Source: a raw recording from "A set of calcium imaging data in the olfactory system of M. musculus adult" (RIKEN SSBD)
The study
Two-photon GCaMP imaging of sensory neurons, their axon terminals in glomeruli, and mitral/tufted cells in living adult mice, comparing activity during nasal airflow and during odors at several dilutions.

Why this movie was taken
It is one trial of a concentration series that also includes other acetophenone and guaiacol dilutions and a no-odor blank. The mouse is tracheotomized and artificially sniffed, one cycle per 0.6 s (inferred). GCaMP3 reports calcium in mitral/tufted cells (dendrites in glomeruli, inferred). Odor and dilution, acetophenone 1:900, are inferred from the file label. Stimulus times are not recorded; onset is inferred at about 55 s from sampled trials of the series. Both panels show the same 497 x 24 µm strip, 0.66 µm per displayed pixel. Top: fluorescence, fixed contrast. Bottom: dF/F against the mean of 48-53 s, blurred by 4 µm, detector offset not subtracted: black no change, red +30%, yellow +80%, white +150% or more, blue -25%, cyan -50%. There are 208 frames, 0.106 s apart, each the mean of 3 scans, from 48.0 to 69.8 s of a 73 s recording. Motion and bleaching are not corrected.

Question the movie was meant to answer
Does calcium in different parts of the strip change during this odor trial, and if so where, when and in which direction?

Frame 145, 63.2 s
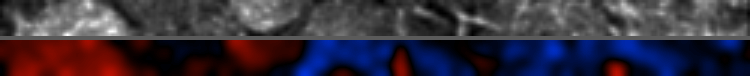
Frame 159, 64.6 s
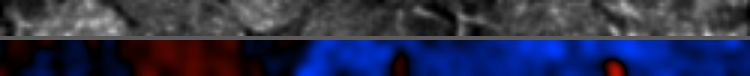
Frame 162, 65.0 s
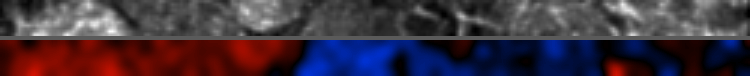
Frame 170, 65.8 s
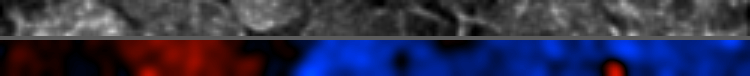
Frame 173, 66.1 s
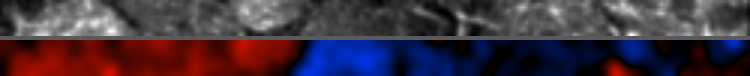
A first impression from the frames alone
Calcium depression grows for seconds after odor excitation ends and still stands at about -15% at the end. Central calcium holds near 55-60% at its sniff peaks until about 61.2 s with little sag, collapses to baseline by 62.1 s, then deepens from about 5-10% low at 63.2 s to 15-20% low after 65 s, with little airflow rhythm. Two features argue against simple transmitter depletion (inference): drive hardly weakened during the odor, and the deficit grows after the drive stops, whereas depletion should be greatest at offset and then recover. Slow GABA-B-type inhibition, presynaptic suppression of sensory release or a calcium-activated potassium current would fit better. Delayed blood-volume absorption over an active glomerulus is a serious alternative, although absorption alone should scale the rhythm and not nearly abolish it. The earlier notes report that guaiacol leaves the depression in other tufts, those it excites.

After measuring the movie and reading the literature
After odor, excited glomeruli follow sniffs weakly
After a six-second odor ends, output-cell dendrites in the glomerulus it strongly excited almost stop following each artificial sniff within about two seconds, while their calcium slides over about four seconds to some 17% below its starting level and stays low to the end; the cause is untested.

The tests that would settle the cause, terminal or glutamate imaging, nerve stimulation, blockers and a red reference, cannot be run on these files. What can be tested is time course, place and repetition.

In this mouse each artificial sniff of clean air makes mitral/tufted calcium rise and fall. Acetophenone 1:900 lifts the central glomerulus by 45-51% per cycle. After the odor its mean passes through zero at 62 s, reaches -8% at 62.6 s and -17 to -19% from 65 to 68.6 s. All four quadrants agree, and the blank trial stays at +3 to +4%. The first reader's description is right.

The rhythm changes its reading. It falls to about a fifth of baseline by about 63 s and remains there, while the mean continues down with a time constant of 2 s. The sniff-following deficit is thus complete before the calcium deficit. Decaying excitation over an early, lasting deficit gives this pattern, so growth of the mean does not rule out depletion or desensitisation. Equally, a rhythm already at its floor cannot reveal inhibition that still builds.

Counted over hand-drawn regions, low calcium with weakened rhythm follows odor in 11 of 13 excited region-odor pairs, 1 of 9 suppressed pairs and 0 of 13 others. The regions are not independent and the criterion was chosen afterwards. The seconds-long deepening to beyond -15% is seen in 1 of 13. In guaiacol, the left and round tufts are deepest at 62.7 s and then recover. At acetophenone 1:100 the core remains excited for about 7 s after offset.

Several results oppose a simple account. After-effect size does not follow excitation: the right-central glomerulus rises 56% to guaiacol and falls only 4-6% below baseline, yet after a 22% rise to acetophenone it falls 11%. The core is -9% after an 8% guaiacol response. A suppressed region at acetophenone 1:100 stays at -15% with half its rhythm (all). Column correlations are strong only for acetophenone 1:900.

Absorption, lateral motion and pump failure do not account for it; axial movement is not fully excluded, and the excerpt ends before recovery.

Reduced sensory drive is the leading explanation, by inference. Closest in print is peripheral habituation of glomeruli after odor (PMC4585128), with suppressed glutamate accompanying suppressed M/T calcium (PMC8059884). Post-odor loss of the airflow rhythm ahead of mean calcium was not found, but the probable source paper could not be opened.

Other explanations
1. Slow postsynaptic inhibition or K+ current building after offset (first reader): about 25%. For: mean deepens to about 67 s with little rhythm left; point (e) above. Against: rhythm deficit does not build; Gua900 left and round are deepest at 62.7 s. Not excluded, because rhythm is at its floor and cannot report further inhibition.
2. GABA-B or dopamine presynaptic suppression, or vesicle depletion: belongs to the reduced-drive family; not separable here. The first reader's argument against depletion does not follow, because decaying excitation over a constant or recovering deficit also makes the mean fall for seconds.
3. Lateral or persistent network inhibition: about 15%. For: Acp100 'right' remains low after being suppressed; columns 135-220 rise to +16% in Acp900 while core is low. Against: 11 of 13 excited versus 1 of 9 suppressed pairs.
4. Blood volume, focus or bleaching as main cause: about 5%. Mean keeps 0.83 of raw (about 0.63 black-level-subtracted) while rhythm keeps about 0.2, so scaling alone fails. An added contribution and axial movement cannot be excluded without a reference dye.
5. Odd or failing sniff pump: about 1%; left and round ROIs keep rhythm at 0.99-1.23 of baseline in the same seconds.
The remainder, about 5%, is unknown.

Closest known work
Nearest opened: PMC4585128: after 30 s odor, GCaMP2 glomerular responses to odor are reduced for minutes, while nerve-evoked responses are not, placing adaptation in the periphery. Same: seconds-to-minutes loss of sensory-driven glomerular response after odor. Differs: tests with odor pulses, not clean airflow; no sub-baseline calcium or rhythm loss in passages read. Left as new, if the source does not show it: the airflow rhythm lost promptly while the calcium mean lags.
PMC8059884 (opened): M/T suppression nearly always accompanied by glutamate suppression. Same: low M/T calcium from reduced drive. Differs: measured up to 0.5 s after offset.
PMC13116878 (opened): basal glomerular activity depends partly on airflow and sensory neuron firing. Differs: no post-odor rhythm loss in passages read.
PMC5719977, PMC6397952, PMC6597857, PMC3610170, PMC6175855: opened, selected passages; adaptation, concentration decrement, inhalation-linked or offset kinetics, not this. PMC10904487 and PMC8275716: opened, search terms absent. PMC3761593 (odor afterimage): not available. PMC4463813, PMC8982644 (mitral afterhyperpolarisation): openings only.

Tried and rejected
Rejected as main cause: repeated frames, saturation, lateral shift; pure absorption scaling; pump failure; phase cancellation between quadrants; low-calcium indicator compression alone; measurement floor for residual rhythm.
Could the display have produced it? Averaging 3 scans (0.106 s) only slightly reduces a 0.6 s rhythm, and equally before and after. The 4 um blur mixes adjacent columns but not time. The colour mapping was decoded from the stated scale, so absolute percentages are approximate; the grey panel shows the same time course. The single optical plane leaves axial movement open. Excerpt 48-69.8 of 73 s and the single 48-53 s baseline hide recovery and slow drift.
Claims dropped from my first version: that depression always belongs only to excited glomeruli (Acp100 'right' contradicts); that late minima occur only in the core (mid in Acp900 and mid, Yproc and G4 in Gua900 reach minima at 64.5-65.7 s, though shallow); '20 SD' as a test, because slow wander exceeds cycle SD; central correlation 0.95-0.97 throughout (it is 0.90-0.91 at 62-65 s). Many fast-phase fits did not converge and are not used.

